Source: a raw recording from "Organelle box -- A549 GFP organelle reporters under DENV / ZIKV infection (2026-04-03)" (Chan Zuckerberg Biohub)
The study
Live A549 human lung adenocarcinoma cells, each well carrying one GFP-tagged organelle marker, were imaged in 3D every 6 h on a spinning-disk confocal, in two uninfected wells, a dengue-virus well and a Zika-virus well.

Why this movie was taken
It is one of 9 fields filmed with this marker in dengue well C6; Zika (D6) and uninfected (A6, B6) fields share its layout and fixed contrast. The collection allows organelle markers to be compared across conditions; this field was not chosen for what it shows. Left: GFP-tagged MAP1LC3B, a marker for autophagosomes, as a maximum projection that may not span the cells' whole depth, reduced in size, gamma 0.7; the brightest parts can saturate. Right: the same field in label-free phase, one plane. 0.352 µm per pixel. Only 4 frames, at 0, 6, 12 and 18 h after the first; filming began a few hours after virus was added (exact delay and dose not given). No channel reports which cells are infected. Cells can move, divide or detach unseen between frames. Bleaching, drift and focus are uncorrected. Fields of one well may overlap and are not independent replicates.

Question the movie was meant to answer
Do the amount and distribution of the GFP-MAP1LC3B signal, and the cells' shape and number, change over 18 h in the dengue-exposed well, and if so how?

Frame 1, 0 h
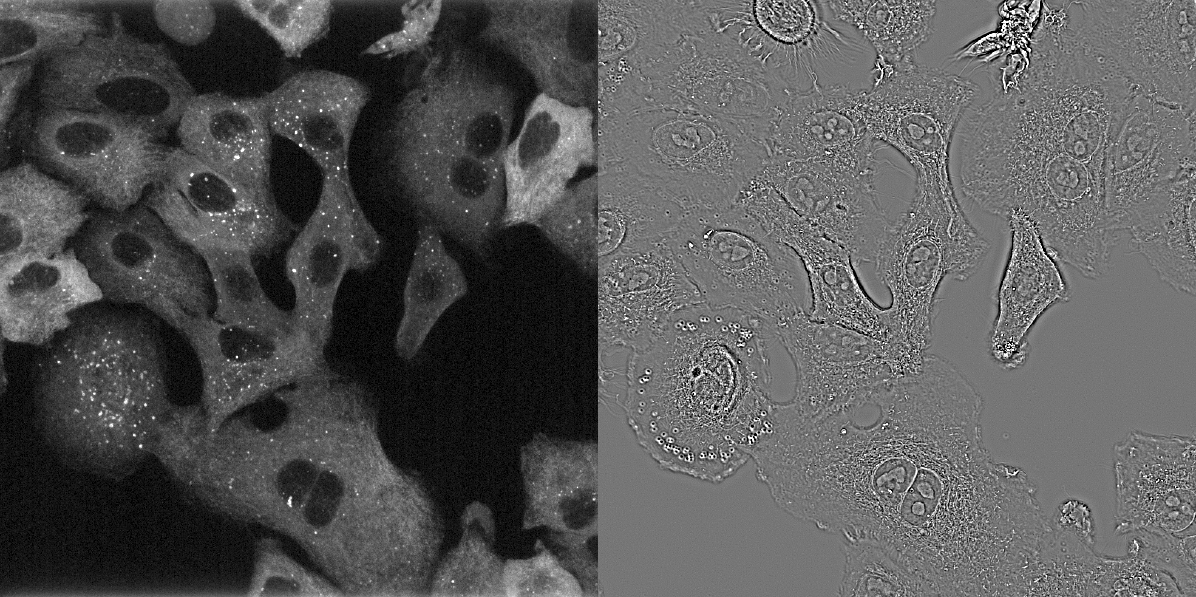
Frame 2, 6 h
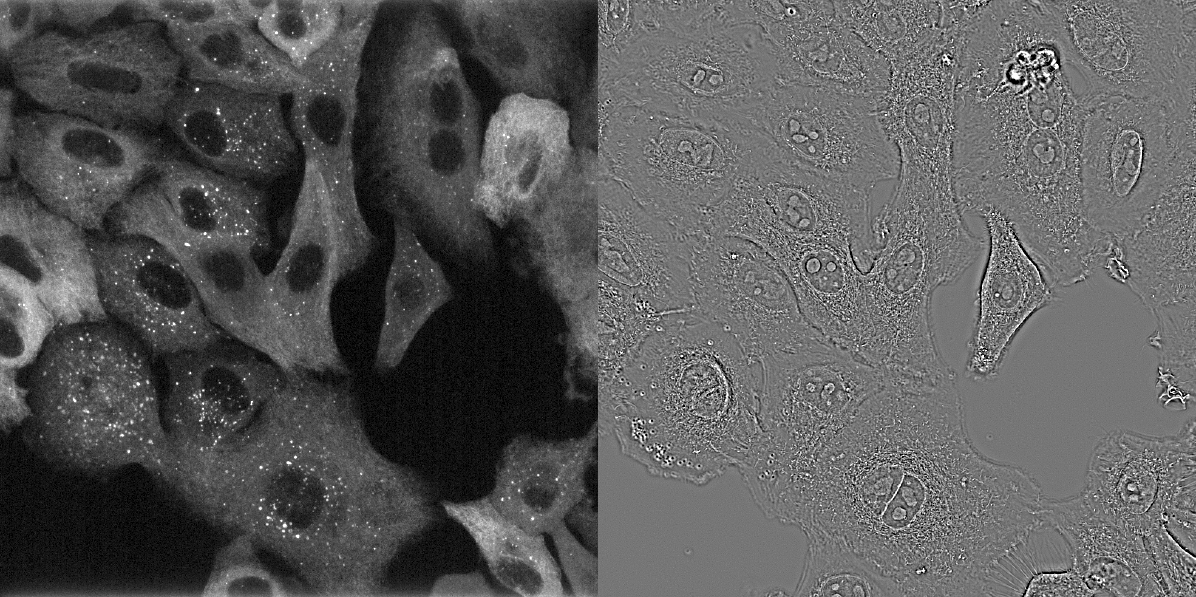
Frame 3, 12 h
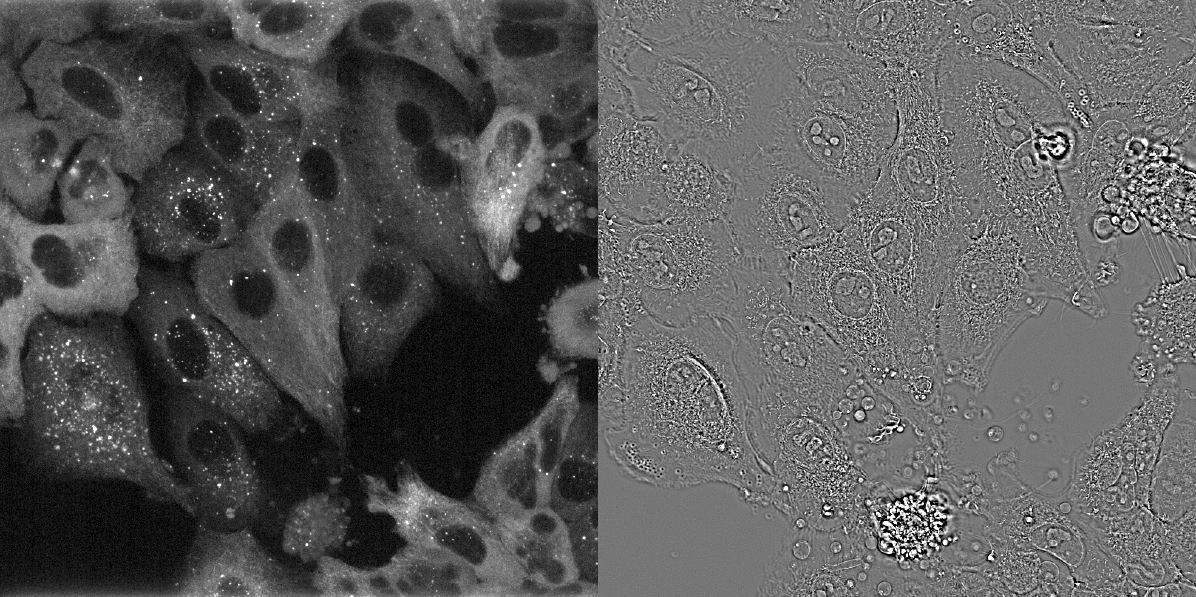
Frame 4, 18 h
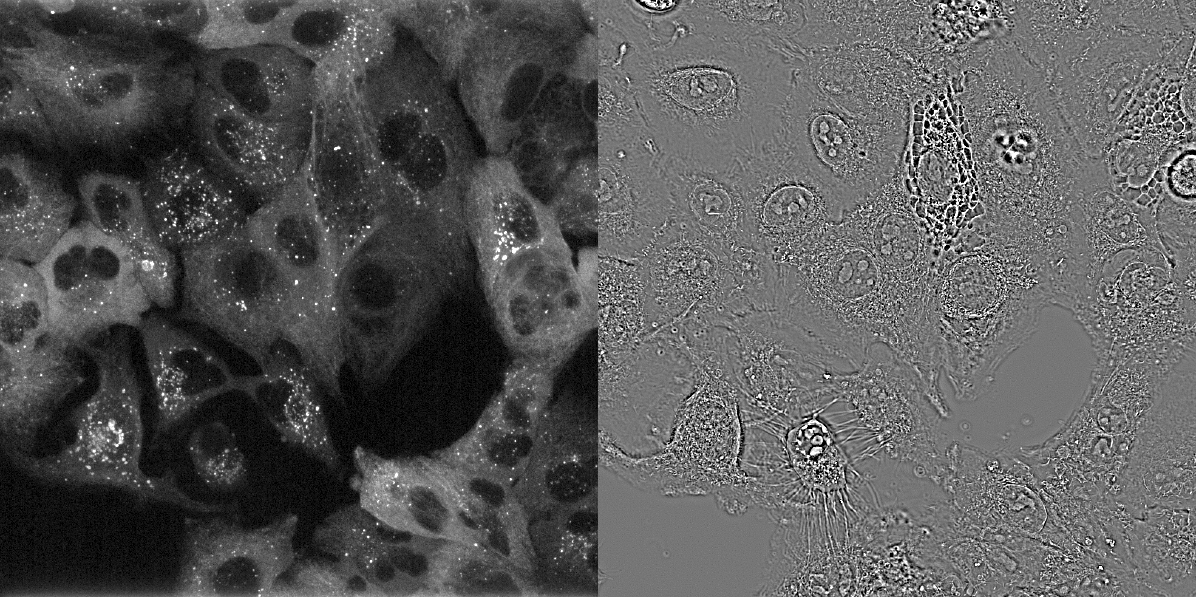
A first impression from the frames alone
Mesh-like vacuolation appears within 6 h in two cells and LC3B does not clearly outline it. At 18 h phase shows two cells packed with vacuoles separated by thin cytoplasmic strands; the notes record ordinary cytoplasm 6 h earlier in the traceable one. LC3B does not clearly outline the vacuoles, which argues against giant autophagosomes and against strong LC3 conjugation to single membranes of swollen endolysosomes. Swollen ER (paraptosis-like), macropinosomes or PIKfyve-type endosome swelling remain possible. The sharp onset and all-or-none difference from neighbours suggest a threshold event. A link to dengue is a guess.

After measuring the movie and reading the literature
Two cells in dengue well become foam-like
In one dengue-exposed field, two of roughly 30 lung cells looked packed with bubbles at the last time point, one of them within six hours of looking normal, and the autophagy marker showed no strong rings around the bubbles.

What could not be tested comes first: nothing here reports infection, the identity of the compartment, viability or depth, and a key supporting test came out against me. Phase and GFP texture correlate no better in the mesh cells (0.19, 0.11) than in ordinary cytoplasm of the same field (95th percentile 0.20). That the mesh consists of intracellular vacuoles is therefore an inference from shape and from GFP being lower in the lumens.

What is seen: at 18 h, 2 of roughly 30 A549 cells in this dengue-exposed field are filled with close-packed dark compartments about 2-3 µm across around a visible nucleus, while neighbours in the same plane look ordinary. In the one traceable cell this arose between 12 and 18 h: phase SD went from 37 to 69 while a control region stayed at 36. The other cell cannot be followed, because a dying cell covers or adjoins its site at 12 h. A strict detector found clustered lumens only at 18 h (33, against 0 earlier).

GFP-LC3 rises gradually away from the lumens. Adding artificial rims shows that one of about 50% or more would have been visible, and 25% only marginally. So large autophagosomes or strong LC3 coating are unlikely, while weak rims remain possible, particularly in a reduced maximum projection. Swollen ER, endolysosomes and macropinosomes stay open.

The full mesh appears in 0 of 5 other fields. Milder vacuoles occur in one dengue and one Zika field. Relaxed late counts are highest in the main movie (122), Zika (65) and one other dengue field (21), but debris inflates them, and the third dengue field (8) lies within the uninfected range (0-12). This is not evidence of a dengue effect. Debris also lies next to the centre cell at 18 h, so a response to dying neighbours, as described for BK polyomavirus late vacuolation, is possible for both cells.

No paper accompanies the record. ER-derived vacuolation is known for Zika (the primary paper was unreadable), dengue exposure vacuolates blood monocytes, and A549 cells vacuolate under a drug. What remains new is an anecdote: two dengue-exposed A549 cells, one with onset bracketed to six hours. Blind counts in the ER (NCLN) and LAMP1 wells would be the decisive next look.

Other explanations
Compartment (exclusive). 1. ER swelling, paraptosis-like, about 45%. For: reported for Zika-infected cells. Against: Zika, not dengue; no ER label here; most cells unaffected. 
2. Endolysosome or macropinosome swelling, about 40%. For: A549 form macropinosome vacuoles within 4 h of a drug; such vacuoles did not colocalise with GFP-LC3 in MCF7. Against: no fluid-phase or LAMP1 label here. LC3 does not separate 1 from 2. 
3. Other, including oncotic swelling, about 15%; no viability dye.
Trigger (not exclusive of the above). 4. Response to dying neighbours, about 25%. For: a dying cell at or beside the right cell at 12 h; at 18 h debris clumps lie just right of and above the centre cell, correcting my earlier statement that it had none; BK polyomavirus late vacuolation mainly affects neighbours of lysed cells. Against: many cells near debris look normal; timing unresolved. 
5. Spontaneous, stress or light damage, about 40%. For: only 2 cells. Against: no full mesh in 8 frames of two uninfected fields, a weak test for so rare an event.
6. Optical, surface or overlying-cell pattern, about 15%. For: one phase plane; GFP correlation within the ordinary range. Against: neighbours in the same plane normal; the mesh is polygonal around a nucleus; identified debris looks different; GFP reduced in lumens.

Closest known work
Nearest opened: PMC8121593 (passages read): dengue exposure raised vacuolated monocytes in whole blood to 82.5% v 24.1% mock at 24 h. Same virus; differs in cell type, fixed Giemsa staining, no onset time in the passages read. 
PMC7508361 (passages read): paraptosis-like vacuolation in Zika-infected myoblasts at 48 h; other virus and cell. 
PMC6971992 (passages read): review; ER-derived vacuoles by time-lapse and electron microscopy in Zika-infected cells. 
PMC5470047 (Monel 2017): tried, not in the open collection; known only through citing papers; I could not check whether it tested dengue or LC3. 
PMC7697661 (passages read): vacuoles in Zika-infected neural progenitors. 
PMC9267113 (passages read): drug-induced macropinosome vacuoles in A549; not colocalised with GFP-LC3 in MCF7; no virus. 
PMC11581322 (passages read): BK polyomavirus endolysosomal vacuolation, late wave next to lysed cells. 
Left as new: only an anecdote, 2 dengue-exposed A549 cells, 1 with onset bracketed to 6 h, without strong LC3 rings.

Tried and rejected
GFP-phase registration as independent proof: failed against ordinary boxes, dropped. 'LC3 does not outline the vacuoles': narrowed to no strong rim after the synthetic control. 'Two cells within 6 h': kept for one. 'Threshold event': not testable at 6 h sampling. 'No dying neighbour at the centre cell': withdrawn. Virus-specific effect: not shown; relaxed counts overlap for DENV_1 and uninfected. 
Raw-data handling: the maximum projection can hide GFP holes or rims by overlaying cytosol or other cells; size reduction and gamma blur rims (I inverted gamma); the single reconstructed phase plane can exaggerate edges and ring. These could hide LC3 rings, but are unlikely to create a mesh confined to two cells. The strict detector's other dense hit (ZIKV_4 frame 3) is at rounded debris. A folder 'other10' that I had not opened was not used.

